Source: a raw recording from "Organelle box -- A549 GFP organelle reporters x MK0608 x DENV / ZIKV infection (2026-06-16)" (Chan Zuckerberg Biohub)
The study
Live A549 human lung adenocarcinoma cells carrying one GFP organelle marker and one mCherry virus reporter are imaged every 6 h, uninfected or infected with dengue or Zika virus, with the viral replication inhibitor MK-0608 or its solvent DMSO.

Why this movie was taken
It is one of 16 fields of the Zika plus DMSO condition for this marker; uninfected and MK-0608 (30 µM) wells are the comparisons. Fields of a well may overlap and are not independent replicates. Top left: GFP-G3BP1, a stress granule marker (maximum projection, perhaps not the whole cell depth). Top right: label-free phase, one plane. Bottom left: mCherry pAL17, a Zika translocation sensor; from general knowledge, such sensors are anchored in the endoplasmic reticulum and enter the nucleus once cut by the viral protease. Bottom right: merge, GFP green, mCherry magenta. Four frames, at 0, 6, 12 and 18 h after the first; filming began a few hours after virus was added, dose not given. 0.353 µm per pixel; gamma 0.7, fixed contrast, bright parts may saturate. No bleaching, drift or focus correction. Cells may move, divide or detach unseen between frames.

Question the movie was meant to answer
Do the distributions of G3BP1 and of the Zika sensor change over 18 h in virus-exposed, vehicle-treated cells, and if so, in which cells and when?

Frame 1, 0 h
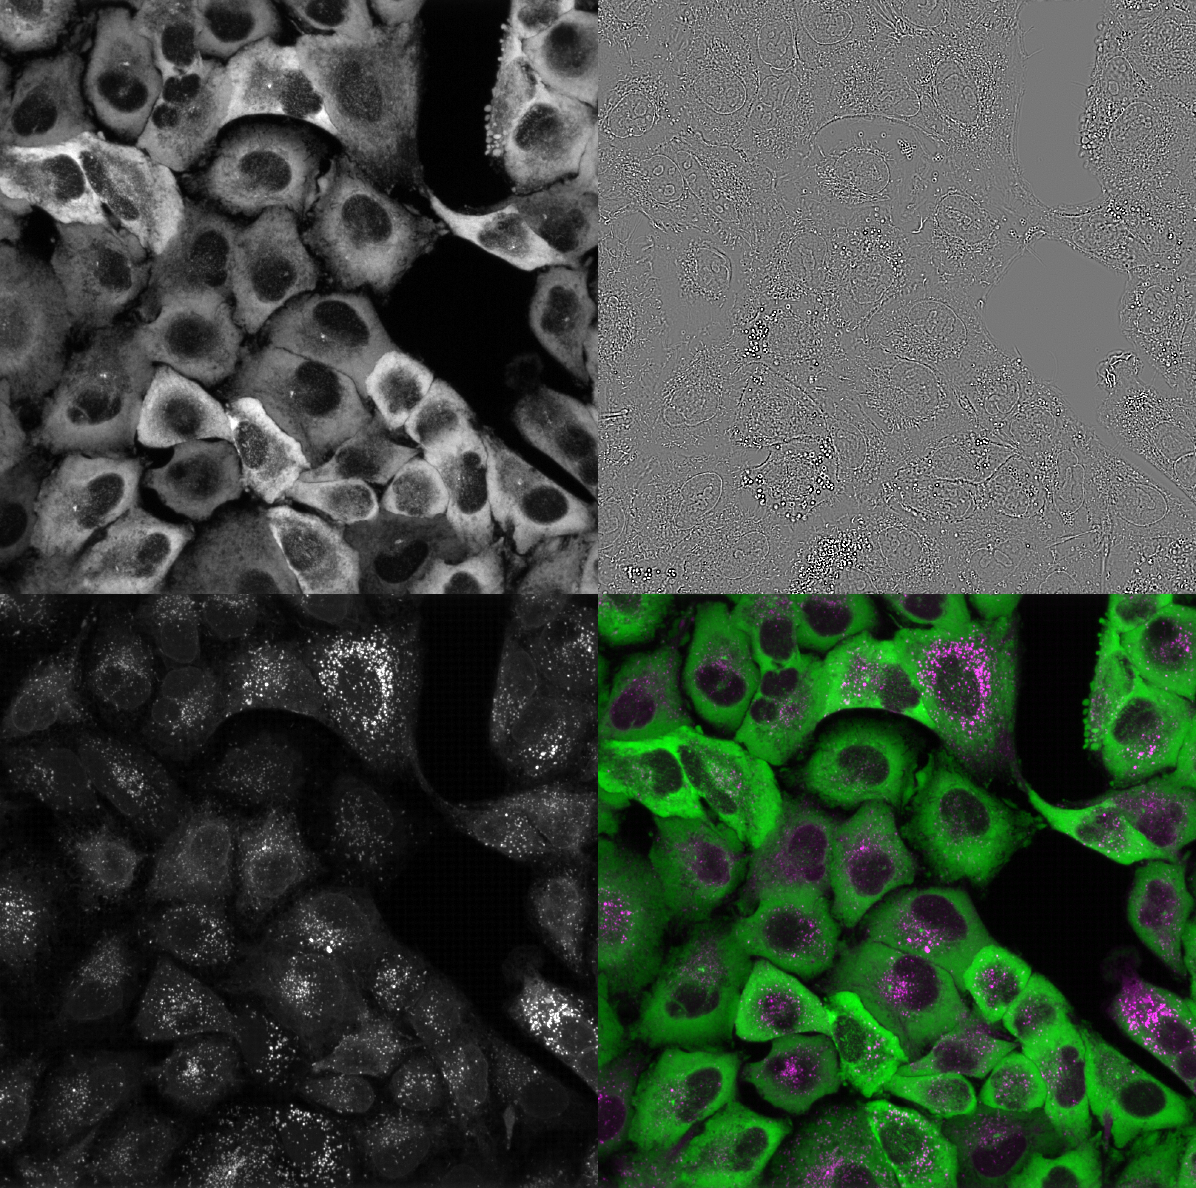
These A549 cells are a lung epithelial line whose translation machinery and ER are what Zika virus needs. G3BP1 is an RNA-binding protein that is normally dispersed in the cytoplasm; when translation initiation stalls, for example after double-stranded RNA activates PKR, it condenses with untranslated mRNA into stress granules. In other work, Zika hinders that condensation (PMC5531678), so infection need not produce granules. The sensor reports a different step: Zika makes its polyprotein at the ER, and once the viral protease is active it should cut the sensor free, letting mCherry enter the nucleus. DMSO leaves replication unblocked.

A few hours after virus addition, the cells look largely unstressed by this measure: G3BP1 fills the cytoplasm smoothly and spares the nuclei, with only isolated small foci in a few cells, about as many as in uninfected fields and too sparse to call a stress granule response. Its level varies widely between neighbours, probably from uneven transgene expression. The sensor gives a faint reticular cytoplasmic signal and a thin rim around many nuclei, as expected of a protein held in the ER and nuclear envelope, plus many juxtanuclear puncta, perhaps mCherry accumulating in lysosomes or as aggregates. A weak haze lies over the nuclei at about the cytoplasmic level, as it does in uninfected cells, so protease activity is not yet evident, though this cannot show which cells are infected. Most nuclei are smooth ovals, but a few are already notched or lobed. The cells form a spread, nearly continuous sheet with open gaps; one cell bordering a gap carries small surface blebs.

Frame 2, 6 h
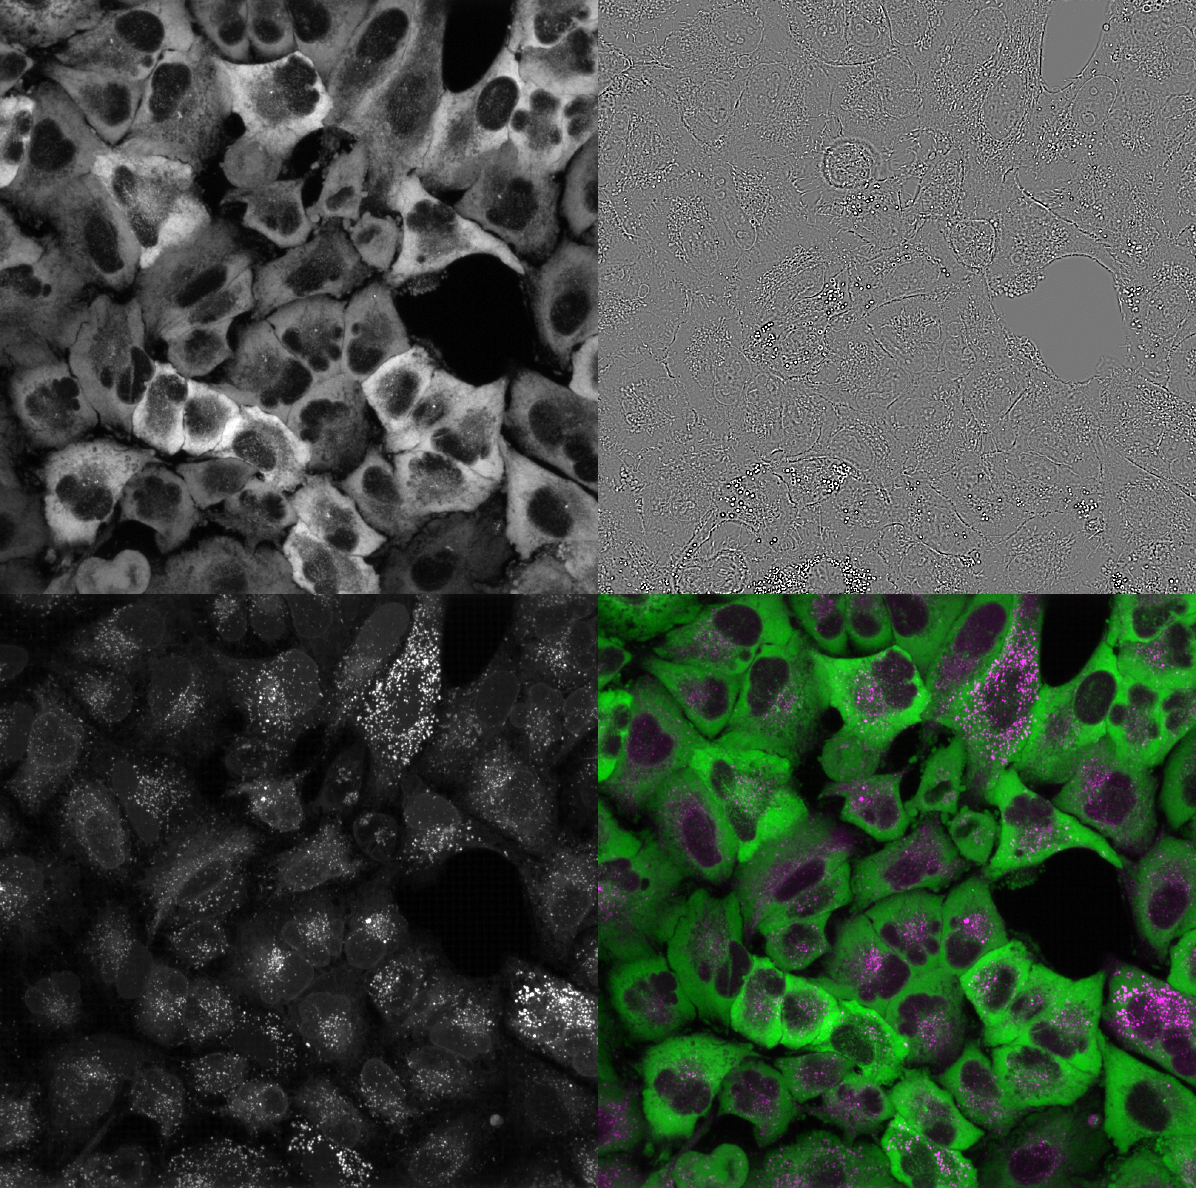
The sheet is still growing and dividing, and neither readout yet separates these virus-exposed cells from uninfected ones. Cells have narrowed the gaps, two small neighbours with bar-shaped G3BP1-free regions are probably daughters finishing division, and a rounded cell with no G3BP1-free nucleus is probably in mitosis, when the nuclear envelope is open.

More cells now have notched or multilobed G3BP1-free areas around a hazy juxtanuclear zone where sensor puncta often gather. The sensor outlines the lobes as it outlines oval nuclei, so they are nuclei rather than vacuoles. In other work, Zika gathers ER into a toroidal replication compartment beside the nucleus (PMC13517270), which could indent it. But uninfected A549 cells of this experiment lobe their nuclei as often over the same hours, so the shape is not evidence of infection here; crowding, abnormal division or a trait of this reporter line could produce it.

G3BP1 stays diffuse with sparse foci, so translation is not visibly stalling, or condensation is being suppressed. A weak, even sensor signal fills a few nuclei to about twice the surrounding cytoplasm. These may hold the first cleaved mCherry, but uninfected fields contain a few comparable nuclei, so protease activity cannot be called.

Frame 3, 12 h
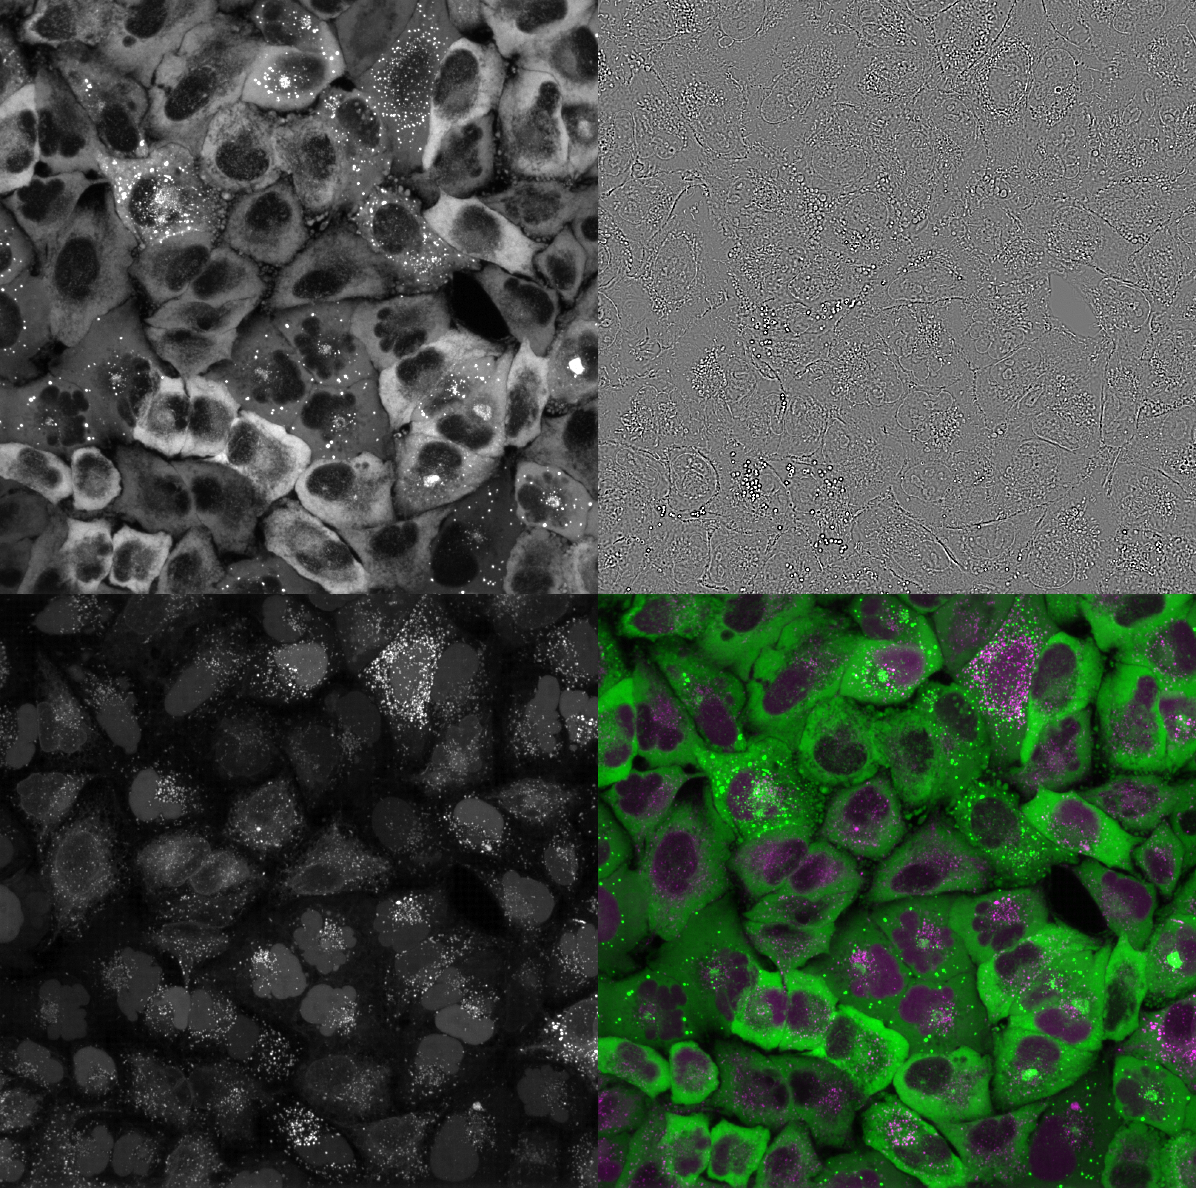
The Zika protease is now probably active in about half the cells, and a subset has begun condensing G3BP1. Sensor mCherry fills many nuclei clearly above the surrounding cytoplasm, the typical nucleus now holding about twice the cytoplasmic level, and the envelope rim is lost in these cells, as expected if the sensor has been cut off the ER membrane. It fills lobed and oval nuclei alike. Uninfected fields at this time show no such shift.

G3BP1 responds in fewer cells. Foci have risen roughly fivefold since 6 h and are concentrated in about fifteen cells, as many small round bodies scattered through the cytoplasm and clustered beside the nucleus. They may be stress granules formed as viral RNA activates PKR, but A549 cells with active RNase L answer double-stranded RNA with smaller, rounder G3BP1 bodies instead (PMC7008361), and G3BP1 alone cannot tell these apart. A few cells also hold G3BP1 in one compact patch beside the nucleus, perhaps at the replication compartment or as an aggregate.

The two readouts are coupled mainly in one direction. Nearly all foci-bearing cells have nuclei brighter than their cytoplasm, even those whose nuclei look dim, which probably express little sensor. Many cells with sensor-filled nuclei keep G3BP1 smooth, as if condensation is suppressed or delayed.

The sheet still spreads, nearly closing the large gap.

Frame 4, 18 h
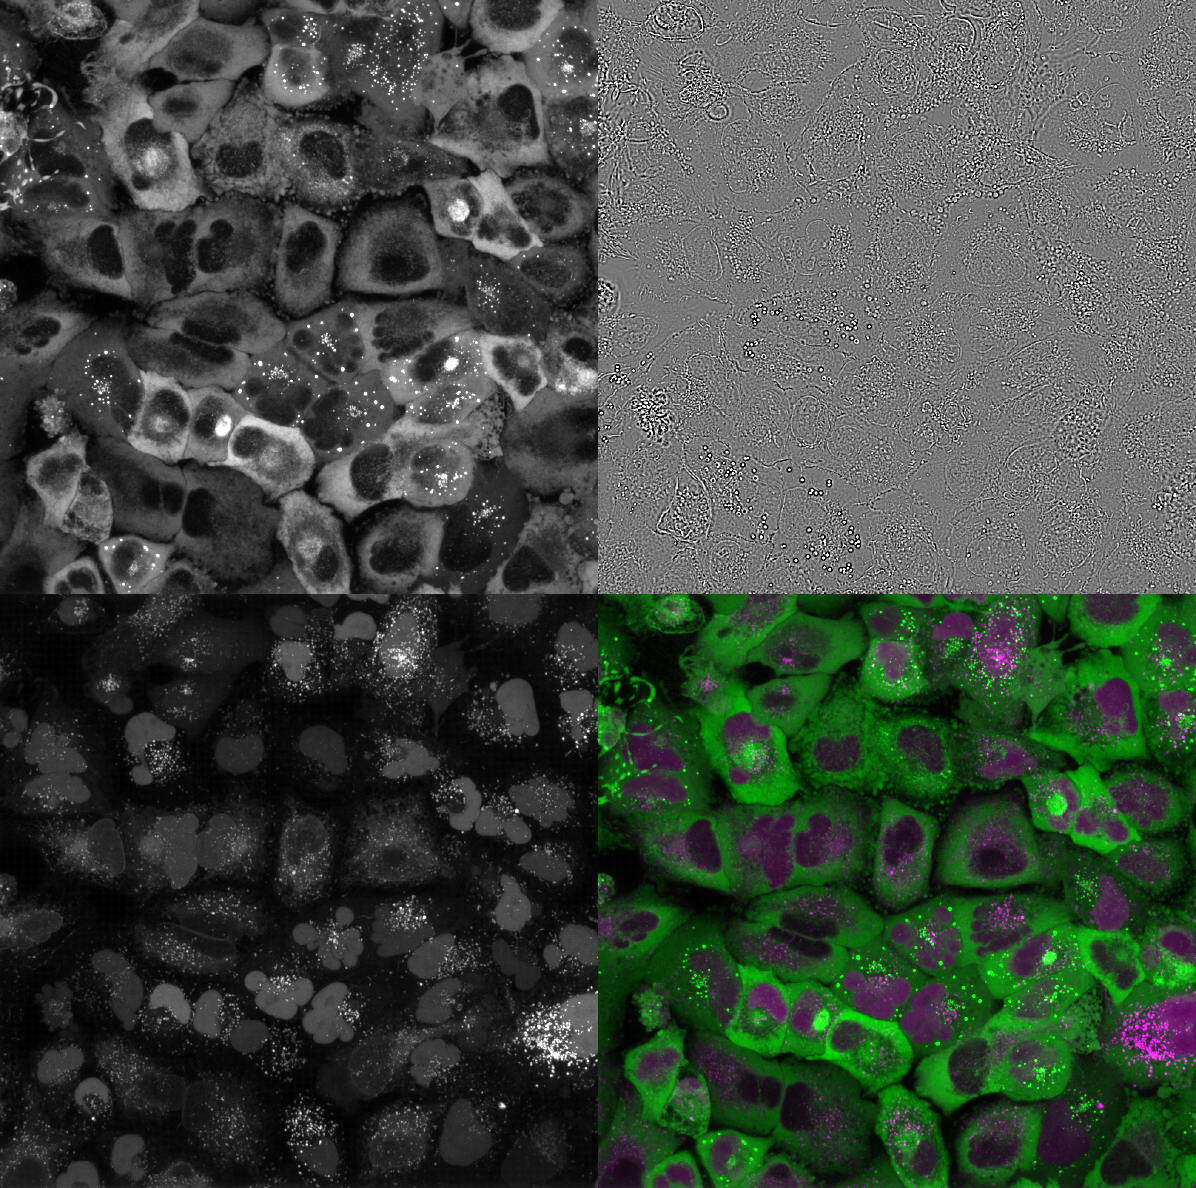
The protease readout has strengthened more than it has spread, while G3BP1 assemblies grow in some cells, disperse in others, and some cells are dying. In nuclei already filled, sensor mCherry now stands further above an emptier cytoplasm, the typical ratio rising from about two to three, as cleavage product probably accumulates. The share of filled nuclei is little changed. A minority of cells still keep a reticular, rim-outlined sensor and smooth G3BP1 and may be uninfected or at an earlier stage.

In the dim cells with lobed nuclei, which can be recognised from 12 h, the G3BP1 foci are larger and brighter, many gathered in the juxtanuclear zone. Foci there have not become fewer, so continued recruitment explains this better than fusion alone. Elsewhere, the two cells most crowded with foci at 12 h are no longer recognisable as such: cells in their places hold only fine juxtanuclear specks, so condensation may be reversible, though identity across six hours is uncertain. Across the field the number of foci is unchanged.

One of three adjacent bright cells has turned a diffuse pool into a dense juxtanuclear body, and the rest of its cytoplasm has dimmed. Its size and single position suggest an aggregate or aggresome-like deposit rather than ordinary stress granules. Neighbours with sensor-filled nuclei still keep G3BP1 smooth, so the two readouts remain only partly coupled.

Shrunken, mottled or vacuolated cells and fragments now sit in the sheet, and small new gaps have opened. This is probably a cytopathic effect, since two uninfected fields grew to crowded, largely intact sheets by this time.

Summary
Zika makes its polyprotein at the ER, where its protease should cut the sensor and let mCherry enter the nucleus. Viral RNA can also activate PKR, stall translation and drive G3BP1 into stress granules, which Zika hinders in other work (PMC5531678).

At 0 h, G3BP1 was smooth and cytoplasmic, and the sensor marked ER-like cytoplasm, nuclear rims and puncta. At 6 h neither readout differed clearly from uninfected cells: the sheet was growing and dividing, and many nuclei were lobed, but uninfected nuclei lobe as often. By 12 h mCherry clearly filled about half the nuclei, and about fifteen cells had formed G3BP1 foci or compact juxtanuclear patches. By 18 h the filled nuclei stood out more strongly without becoming much more numerous; G3BP1 assemblies had grown in some cells while others apparently lost theirs, and shrunken or fragmented cells suggested a cytopathic effect. The surviving sheet closed its large gap, so many cells could still spread while infection probably advanced, though small gaps opened late.

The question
Yes, both distributions change, mainly between 6 h and 12 h. The typical nuclear sensor level is about 1.1 times the cytoplasm at 0 h, 1.2 at 6 h, 2.1 at 12 h and 3.2 at 18 h. G3BP1 stays essentially diffuse through 6 h, then condenses in a minority; foci rise about fivefold by 12 h and their total is level at 18 h. Nearly all foci-bearing cells measured have nuclei brighter than cytoplasm, while many sensor-filled cells keep G3BP1 smooth. Two uninfected DMSO fields and one uninfected MK-0608 field show neither change. One Zika plus MK-0608 field stays near baseline through 12 h, then shows weaker nuclear entry and foci in a handful of cells at 18 h, consistent with delayed replication. A second field of this well follows the same course. The changes therefore probably depend on infection and replication, but each condition checked is one well, six-hour gaps blur onset, and no viral marker identifies infected cells.

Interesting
1. Nuclear lobing does not mark infection at 6 h, because uninfected cells of this line show it equally. At 12 h, about 60% of nuclei were deeply indented in two Zika fields against about 40% in two uninfected ones, so the replication compartment may exaggerate an existing trait. Confidence is high for the first point, low for the second, since nuclei were outlined only by excluded G3BP1. Test with a DNA or lamin label at matched density, plus NS3 or double-stranded RNA staining.

2. G3BP1 takes two forms: small round foci, and a single dense juxtanuclear body that in one bright cell forms as the diffuse pool dims. The foci may be stress granules or RNase L-dependent bodies, which A549 cells make in response to double-stranded RNA and which are smaller, rounder and independent of PKR (PMC7008361). The dense body may be an aggregate favoured by overexpression. Confidence is moderate for the forms, low for their identity. Test with PABPC1 staining, emetine (which spares RNase L bodies), RNase L or PKR knockouts, photobleaching recovery and endogenously tagged G3BP1.

3. Foci appear almost only in cells whose sensor has entered the nucleus, including cells that express little sensor, but most such entry occurs without foci. This fits condensation as a response within infected cells rather than bystander stress. Cells crowded with foci at 12 h seem to lose them by 18 h, so some smooth cells could lie before or after an episode. Confidence is moderate for the coupling, low for the dispersal. Test with single-cell viral RNA FISH, phospho-PKR staining and imaging every 30 minutes.

